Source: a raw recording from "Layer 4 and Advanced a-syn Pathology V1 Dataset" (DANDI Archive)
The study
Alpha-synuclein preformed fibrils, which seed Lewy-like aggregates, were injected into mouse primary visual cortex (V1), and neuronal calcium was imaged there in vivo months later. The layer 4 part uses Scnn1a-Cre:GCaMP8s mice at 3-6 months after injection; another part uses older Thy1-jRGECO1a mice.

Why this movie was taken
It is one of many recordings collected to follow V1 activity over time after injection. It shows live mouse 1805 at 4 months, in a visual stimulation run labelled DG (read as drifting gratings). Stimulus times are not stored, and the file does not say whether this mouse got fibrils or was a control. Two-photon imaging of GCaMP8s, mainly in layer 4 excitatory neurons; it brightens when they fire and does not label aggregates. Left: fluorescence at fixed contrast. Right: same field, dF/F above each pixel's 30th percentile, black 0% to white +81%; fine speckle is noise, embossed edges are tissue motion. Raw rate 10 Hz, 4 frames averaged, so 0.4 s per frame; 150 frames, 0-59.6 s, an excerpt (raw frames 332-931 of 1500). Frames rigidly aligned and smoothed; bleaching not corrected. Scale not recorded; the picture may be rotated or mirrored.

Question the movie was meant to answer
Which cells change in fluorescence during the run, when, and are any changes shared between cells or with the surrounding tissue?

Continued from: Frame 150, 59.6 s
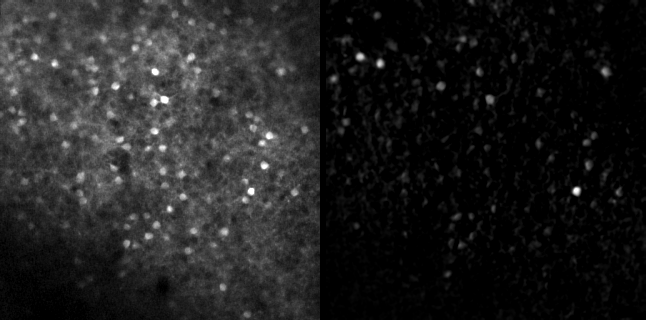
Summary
Layer 4 excitatory neurons receive thalamic and local cortical input, and inhibition limits how many fire. Spikes let in calcium, which GCaMP8s reports until the cell clears it. Here most neurons stayed quiet while small, changing subsets fired. An edge group was active at 0 s, and firing then moved to cells near the bright adjacent pair, building up from 6 s. One neuron there, the slow climber, stayed high until about 23.6 s, when it, one pair member and an edge soma peaked and declined together; it was low by 26.4 s and fired again briefly at 44 and 58.8 s. Scattered cells rose almost together at 28.8-29.2 s, and far-side neighbours at 36.8-37.6 s and 40.4-40.8 s. The same far-side neuron led both of those episodes and then a longer one from 45.6 to about 53.6 s. An upper band was recruited in sequence at 55.6-57.2 s, and another far-side soma burst at 58.8 s. Single bursts usually faded within one to two seconds, while longer episodes probably needed repeated spiking. Neuropil rose and fell repeatedly across the field, by up to about a fifth.

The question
The movie answers most of this. It clearly shows which cells change and when: the slow climber from 6 to 24 s, one pair member at 9.6 and 23.2 s, the far-side neuron at 37.6 s and from 45.6 s, and a different far-side soma at 58.8 s. Sharing between somata is local and loose. Neighbours overlap at 6.0-7.6, 22.8-23.6, 40.4 and 56.4-57.2 s, but most somata do not join, and no event recruits the whole population. The neuropil behaves differently: about four-fifths of its regional variation is one rise and fall common to the whole field, with weaker local parts, as on the far side at 34.8 and 37.2 s and in the upper band at 56.8 s. Focus changes are unlikely to cause most of these rises, because the tissue hardly moves at many of them (9.6, 26.4, 37.2 s) and the pattern of silent cells does not change with them. A uniform brightness change would raise silent somata in proportion, but their contrast rises only about two-fifths as much. Shared input to dendrites and axons is therefore the best reading, and coherent neuropil fluctuation is known from layer 2/3 of mouse V1 (PMC5519560), though some optical contribution remains possible. Motion does disturb individual cells, most at 31.6, 44.4-45.6, 50.8-52.4 and 53.6-54.8 s. A spontaneous run from another mouse in this dataset has similar field-wide fluctuations, so they need not be visual. Without stimulus times or treatment, no response can be assigned to gratings or pathology.

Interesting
1. The slow climber stayed active for over fifteen seconds and the far-side neuron for about eight, while most cells burst briefly. They may be strongly driven or unusually excitable. I am fairly confident of prolonged activity, because the slow climber's signal later halved in about 0.8 s, but not of the cause. Repeated runs with stimulus times, or targeted recording of spikes, would test this.

2. The bright pair, though touching or nearly so, fired independently overall: their signals were uncorrelated across the run, with overlap mainly at 5.6-8.8 s. One member instead tended to be active with the more distant slow climber (6-11, 23, 43-44 and 58-59 s; correlation about 0.7). This could mean different tuning or inputs within the pair and shared input between separated cells. I am confident of the separation but less sure of the partnership, which rests on few events. Tuning curves, trial-by-trial correlations and paired recordings would help.

3. Thin processes lost signal before their somata after 9.6, 37.6 and 48.4 s, the last two in the same neuron. Dendrites may clear calcium faster, as their high surface-to-volume ratio would predict. My confidence is low, because weak signal, saturated somata and small shifts could imitate this. Fast multi-plane imaging with a calcium-insensitive red marker would separate these, and comparing fibril-injected with control mice would show whether clearance changes.

